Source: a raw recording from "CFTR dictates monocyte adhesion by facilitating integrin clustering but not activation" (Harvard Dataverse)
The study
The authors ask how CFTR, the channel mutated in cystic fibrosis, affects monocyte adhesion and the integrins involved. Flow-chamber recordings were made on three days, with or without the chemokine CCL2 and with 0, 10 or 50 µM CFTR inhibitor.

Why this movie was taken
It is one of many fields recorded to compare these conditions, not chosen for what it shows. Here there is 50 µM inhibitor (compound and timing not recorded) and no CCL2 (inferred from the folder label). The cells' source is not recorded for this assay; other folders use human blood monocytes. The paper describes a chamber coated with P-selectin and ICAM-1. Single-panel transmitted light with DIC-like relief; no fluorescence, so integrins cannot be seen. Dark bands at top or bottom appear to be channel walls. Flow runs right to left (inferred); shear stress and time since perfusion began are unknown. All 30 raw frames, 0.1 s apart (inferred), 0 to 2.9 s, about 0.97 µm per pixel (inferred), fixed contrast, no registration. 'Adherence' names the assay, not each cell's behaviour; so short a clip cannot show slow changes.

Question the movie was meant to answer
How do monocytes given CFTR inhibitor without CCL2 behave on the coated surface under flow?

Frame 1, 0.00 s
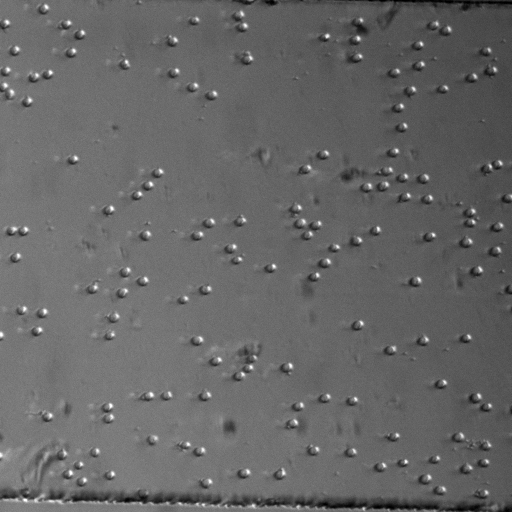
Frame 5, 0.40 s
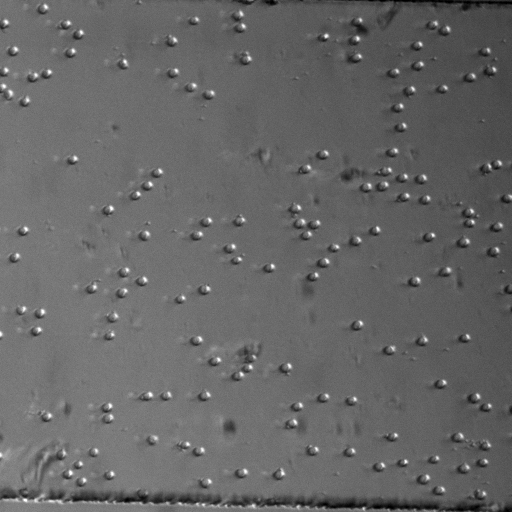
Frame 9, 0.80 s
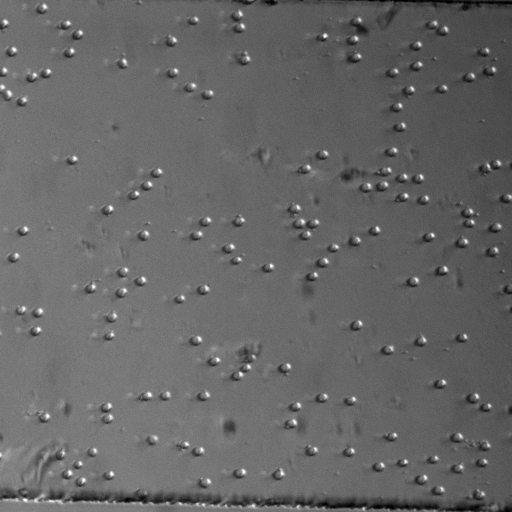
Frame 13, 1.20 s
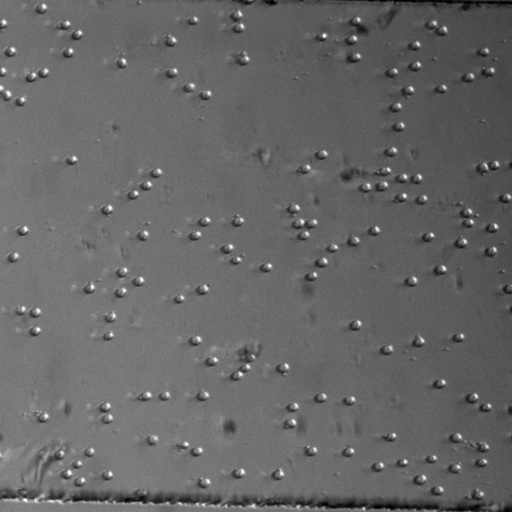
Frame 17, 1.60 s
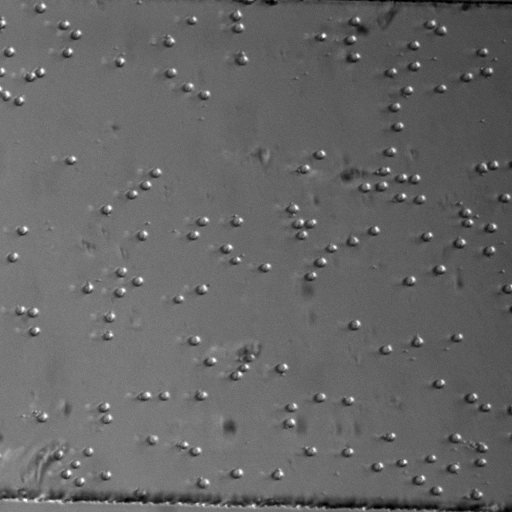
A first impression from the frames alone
Tips on slowly moving monocytes keep pointing across the flow, toward the same wall. The frames show the pointed monocyte moving about three-quarters of a diameter while its tip keeps facing the upper wall. The tip looks most distinct from about 0.9 s on. Two other cells appear to carry similar, fainter points on the same side. Geometry says a sphere rolling that far without slip turns by nearly a quarter turn, so a tip off the rotation axis should swing visibly. Two readings are possible. These cells may roll about an axis running through a protrusion, so rolling selects cells whose protrusion lies along that axis. Or they may slide or drag on anchored contacts without turning. A shared side is harder to explain by chance, although the relief contrast favours one direction. The notes treat one cell only and do not raise the sliding alternative.

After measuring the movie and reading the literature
Points on moving monocytes face both walls
One slowly moving monocyte does keep a small point on one side for three seconds, but other cells point to the opposite wall or their points swing, and the cells' interiors change far more than if they slid rigidly, which fits ordinary rolling although rotation itself could not be measured.

Monocytes here creep downstream by about 7 px in 2.9 s. The first reader saw a pointed cell whose tip kept facing the upper wall, thought two others did the same, and asked whether such cells roll about the tip or slide.

The named cell is real: it travels 8.8 px with its spike staying lateral. The spike strengthens and then fades. Of three cells that fit the description, two hold a lateral tip throughout and one shows it only late.

The shared wall does not survive counting. The same rule applied to both sides finds persistent lateral features in 4 up and 5 down of 86 isolated cells here, and 21 up and 21 down of 308 over four movies. The rule is crude and misses some tips, including the named one at its higher threshold. By eye I found more upward than downward tips, about 15 to 6, without blinding; tilted relief contrast may favour the upper side. Several tips swing. Lateral tips also occur without inhibitor.

Rotation itself could not be measured. A test for the direction of texture drift was null, and a control shows it would miss rolling if both cell surfaces were seen equally. What can be tested is rigid sliding. I slid each moving cell's own first image by 8 px with matched noise and re-tracked it. Its interior pattern should then have kept a correlation of about 0.93. The real value is 0.51, lower in 92 of 92 cells and by more than 0.1 in 85. The named cell falls to 0.61 against 0.91. Three other movies agree. Within cells, intervals of equal duration but more travel lose more pattern in 95 of 108. So rigid sliding is excluded for these cells as a group; rolling is the likeliest cause, and deformation during movement remains possible.

Some results point the other way. Across cells, the link between travel and pattern loss is modest, and absent at long lags in one movie. Six moving CCL2 cells keep much of their pattern by one template but not by another.

A tip near a cross-flow rolling axis would stay lateral during a whole turn, and randomly placed tips would often do so (geometry, not tested). The idea that rolling selects such tips is neither excluded nor supported.

The record is silent on this and the paper was not available. Rolling on P-selectin read from internal marks is known in HL-60 cells (PMC5349612). What is left is a modest description of ordinary rolling in monocytes.

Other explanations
1. Sliding or dragging without turning (about 0.08 for the pointed cells). For: tip slopes near 0 in 59, 92, 98; CCL2 movers keep much of their pattern with one template. Against: all three lose texture well below their own rigid-slide control (0.61, 0.55, 0.42 against 0.91, 0.90, 0.85).
2. Rolling selects or aligns protrusions along the axis (about 0.05). For: cell 86 has protrusions on both lateral sides and strong interior change. Against: several tips swing; no excess over random placement was tested or shown.
3. Sliding with deformation, or active shape change, instead of turning (about 0.12). For: spike 59 grows and fades, while ideal rolling keeps its projected cross-flow height. Against: texture loss follows distance travelled within cells, and some tips move upstream in the cell frame as on a rolling underside. Protrusion growth may act together with rolling.
4. Relief contrast. The bright-dark axis is tilted about 30-40 degrees. It could make upper tips more conspicuous by eye and so create the impression of a shared side; it does not create the tips, which lie outside the outline on both sides.

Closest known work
PMC5349612 (opened, passages) is nearest: HL-60 cells on P-selectin, internal spots repeat each rolling cycle, rotation separated from translation. Same: rolling on P-selectin read from internal marks. Differs: HL-60, dark field, real rotation angles. Left as new: only a description of lateral tips on primary-type slow-moving monocytes, with an indirect test.
PMC4474963 (opened, passages): simulated neutrophils with pseudopods; protrusion affects orientation, including swinging perpendicular to flow; preferred adhesion has the pseudopod upstream. Simulation and brief tethering, not steady rolling.
PMC13685610 (opened, passages): related later study on actin cortex and integrin clustering; nothing on tip orientation in those passages.
PMC4928115 (not opened, abstract): rear tethers and front slings on rolling mouse neutrophils, along the flow.

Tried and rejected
Texture drift direction: null in the main movie; a weak asymmetry (0.04-0.07) in the no-inhibitor field only; control shows limited power. Stuck CCL2 cells as the control for texture: replaced by each cell's own rigid slide, because template mismatch inflates the stuck value. Population bins at lag of 2 s or more were not monotonic with displacement in the main movie. Automatic tip tracking failed in several cells. First centroid tracker lost cell E. First texture script gave no output, rerun as a check. A truly blind tip count was not done.

